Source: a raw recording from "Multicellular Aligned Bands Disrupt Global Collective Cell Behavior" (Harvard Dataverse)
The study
The authors confine primary pig aortic valve interstitial cells to microcontact-printed circular collagen islands, nominally 400 µm across, on polyacrylamide gels of about 20 kPa, and study how the cells behave as a group. The cell type is inferred from the paper; the files are unlabelled.

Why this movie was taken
It is one of many untreated islands imaged about daily on culture days 1-4, in standard medium (DMEM, 10% FBS). Other experiments in the collection used time-lapse or calcium depletion; neither applies here. Single panel, grey, 10x phase contrast, about 1 µm per pixel (inferred), with no fluorescent marker shown. The four frames are at 0.0, 27.4, 50.8 and 80.1 h; the first is about 24 h after seeding. Medium was reportedly changed every 48 h, and a caspase dye (not shown) was added before imaging. The island was relocated and cropped at each visit, so position, focus and contrast vary; black margins lie outside the camera field. Illumination was evened out by background division, then one fixed contrast was applied. Single cells cannot be followed between frames.

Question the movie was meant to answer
How, if at all, do the cells on a confined circular island and their arrangement change over days in culture?

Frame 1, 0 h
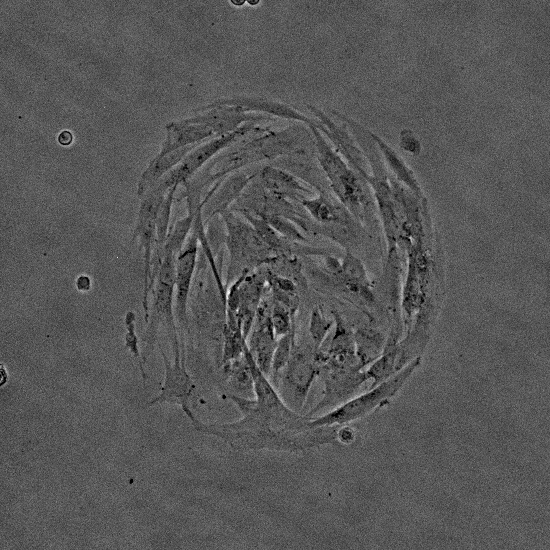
The system is a confined community of aortic valve interstitial cells, the fibroblast-like cells that maintain the collagen-rich matrix of the valve leaflet. From other work, these cells grip collagen through integrins, pull on it with actomyosin, and can become more contractile myofibroblasts on stiff substrates (about 13 rather than 5 kPa in PMC9472021) or under TGF-β. Here the printed collagen offers adhesion only within a disc, while the surrounding polyacrylamide resists attachment, so the cells must share a fixed area and balance their pulling against the gel and one another. The series asks whether that arrangement holds, reorganizes or breaks down over days.

About a day after seeding, the cells have already attached, spread and covered most of the disc. Long spindle cells curve along much of the perimeter, consistent with boundary guidance, in which a cell elongates along an edge it cannot cross. Interior cells are broader and point in mixed directions with only a weak shared lean, and a crowded, granular group sits well below the centre, so circumferential order has not reached the middle. Along the lower margin, coverage is thinner, with flat lamellae spread between elongated cells. The few rounded cells on the bare gel have not spread, which supports effective confinement. Phase contrast shows shape, not force or myofibroblast identity.

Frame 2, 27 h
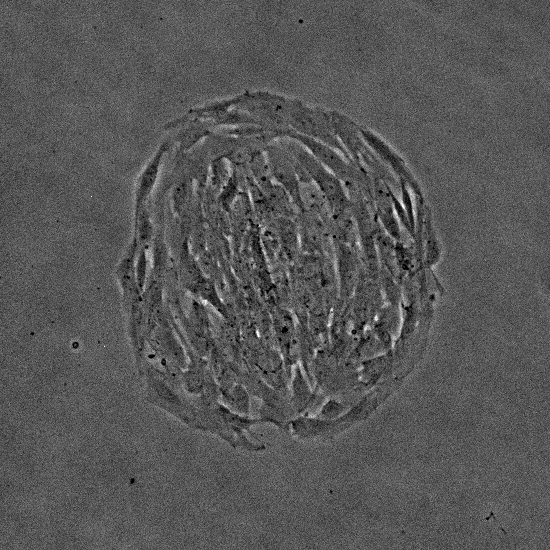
The cells have gone from a loose patchwork to a crowded, collectively aligned sheet. Narrow cells now pack the interior where broad ones pointed in mixed directions, and most of them lie roughly parallel along one axis across the disc, while rim cells still follow the perimeter. Crowded spindle cells tend to align with their neighbours, so order probably spread inward from the rim and between adjacent cells. A circle cannot satisfy both patterns everywhere: along the flanks the two directions agree, but near the two ends of the axis the interior cells meet the rim at steep angles.

Division in serum probably supplied much of the crowding, though no mitosis is caught and rearrangement or narrowing of existing cells could contribute. Cell bodies now occupy much of the thin lower margin, apart from a small notch. The edge remains largely confined, with only small bulges and processes at the sides and beside the notch.

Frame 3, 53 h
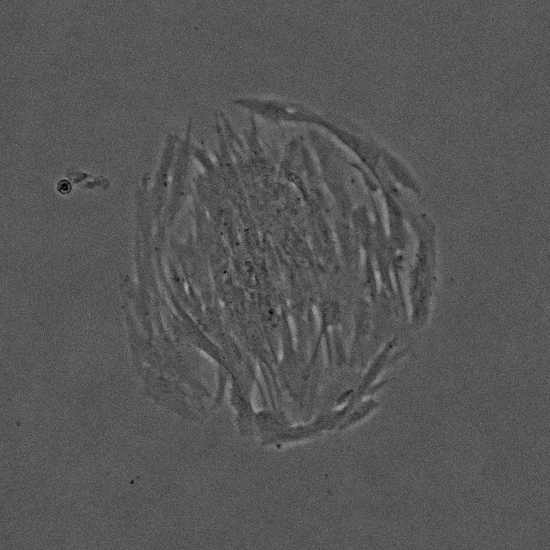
The aligned sheet is holding, but its nearly continuous rim is breaking up, mainly where the two patterns conflicted. At the upper end of the interior axis, the left part of the circumferential band has gone and cells now finish as separate tapered tips pointing outward, with bare gaps between them. Curved rim cells persist at the upper right and along the bottom, but the bottom ones now form a short arc with a notch at each side, where it no longer joins its neighbours along the edge. The flanks still run with the edge, so the interior axis has won only in part. Toward the lower left, long cells form an oblique bundle inside the margin, beside a flatter, thinly covered patch.

Aligned cells probably pull hardest along their length, which would concentrate load on adhesions at the axis ends and could make rim cells retract or detach. Rim cells may instead have turned: in confined rat fibroblasts, edge cells swung from circumferential at 24 h to radial at 48 h, and this needed contractility and cell–cell adhesion (PMC8478414). Local death or migration inward could also open these gaps, and phase contrast cannot separate them. Most of the disc remains occupied, so this is local loss of the margin rather than collapse. Softer focus and contrast could hide thin lamellae in the gaps and make any change in cell number uncertain.

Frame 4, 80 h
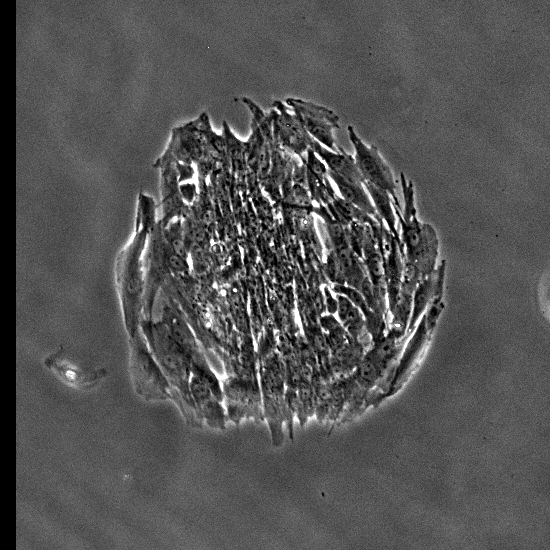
The interior axis now reaches the margin at both ends, while the island as a whole holds. Along the bottom, the curved rim band has given way to a blunt front of parallel cells with short processes pointing outward, and at the upper right the long rim band is now a staggered row of tapered cells. Edge-following cells persist mainly on the flanks, where the two directions agree.

At the top, smooth concave bays hang between pointed tips, the shape expected when contractile cells pull a free edge inward between surviving adhesions. This supports the earlier idea of loaded axis ends, though turning, death or migration could also have removed the rim. Loss is not one-way: at the lower right, long edge-following cells now bridge the notch that interrupted the margin a day earlier, and a broad cell fills space between the former tips at the upper left. Migration, spreading or division could have supplied them. The flat lower-left patch was already occupied and remains so, now with clear nuclei.

Narrow cells still crowd the granular centre, with local clefts and small holes between cells. Sharper focus exaggerates these, so whether cell–cell contacts weakened, or cell number changed, remains uncertain.

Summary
Valve interstitial cells grip a printed collagen disc, and each cell's shape reflects both the boundary it cannot cross and its neighbours' orientation. At 0 h, about a day after seeding, spindle cells curved along much of the perimeter around broader, mixed-direction cells, with thin coverage below. By 27 h narrow cells had crowded the interior along roughly one axis, inside a rim that still followed the edge. Division probably contributed, though none was caught. By 51 h the rim had opened at the upper axis end, where tapered cells pointed outward, and at the lower end only a short arc remained, with a notch at each side. By 80 h the interior axis reached the margin at both ends, concave bays hung between tips at the top, and edge-following cells remained mainly on the flanks, where they had bridged the lower-right notch. Local clefts had appeared. Contractile pulling on adhesions at the axis ends probably helped open the rim, but turning of rim cells, local death or migration could also have done so. The island had not collapsed or detached as a whole at any visit.

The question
Partly answered. The arrangement clearly changes: a circumferential rim around a mixed interior (0 h) becomes a crowded, aligned interior inside a rim (27 h), then the rim opens at one axis end and is reduced to a short arc at the other (51 h), and edge-following order is lost at both (80 h). The cells remain largely confined, and most of the disc stays occupied. The movie does not show why. Force, death, division and cell–cell junctions are not reported, and daily sampling hides individual cell paths. Changing focus weakens comparison of cell number and gaps, especially between 51 and 80 h. The sequence is not universal: of two readable untreated replicates, a similar-sized island (19-2) also aligned and lost edge-following order at its axis ends, but a larger, initially sparser one (4-2) kept edge-following cells around most of its rim to 80 h.

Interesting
1. The interior axis keeps the same direction to within about 10° from 27 to 80 h, and the weak lean at 0 h was already within about 20° of it. Early alignment may therefore amplify an existing bias and be sustained through neighbour contacts or fibres the cells deposit. Gel or print asymmetry could also set it: through 51 h the occupied area is about a tenth longer roughly along this axis. Fairly sure of the persistence, unsure of the cause. Test: compare cell axis with print shape across many islands, image fibronectin and collagen, and remove cells and reseed.

2. Tightly packed, granular cells occupy the middle from 27 h, whereas the main granular group at 0 h lay well below it, so these need not be the same cells. Cells may be layering there, as a process crossing the aligned cells at a steep angle at 80 h hints, or debris or vesicles may be collecting. Low confidence, since phase contrast cannot resolve layers. Test: confocal stacks with nuclear, actin and death markers.

3. An elongated cell with processes at both ends lies on the gel outside the island at 80 h. The 0 h outsiders were mostly round, and at 51 h a round body lay beside irregular fragments that cannot be read confidently as a spread cell. Stray collagen, adsorbed serum protein or cell-made matrix may allow limited attachment. Fairly sure of the 80 h shape, but these are probably different objects. Test: stain the gel for collagen and fibronectin, and follow outsiders by time-lapse.

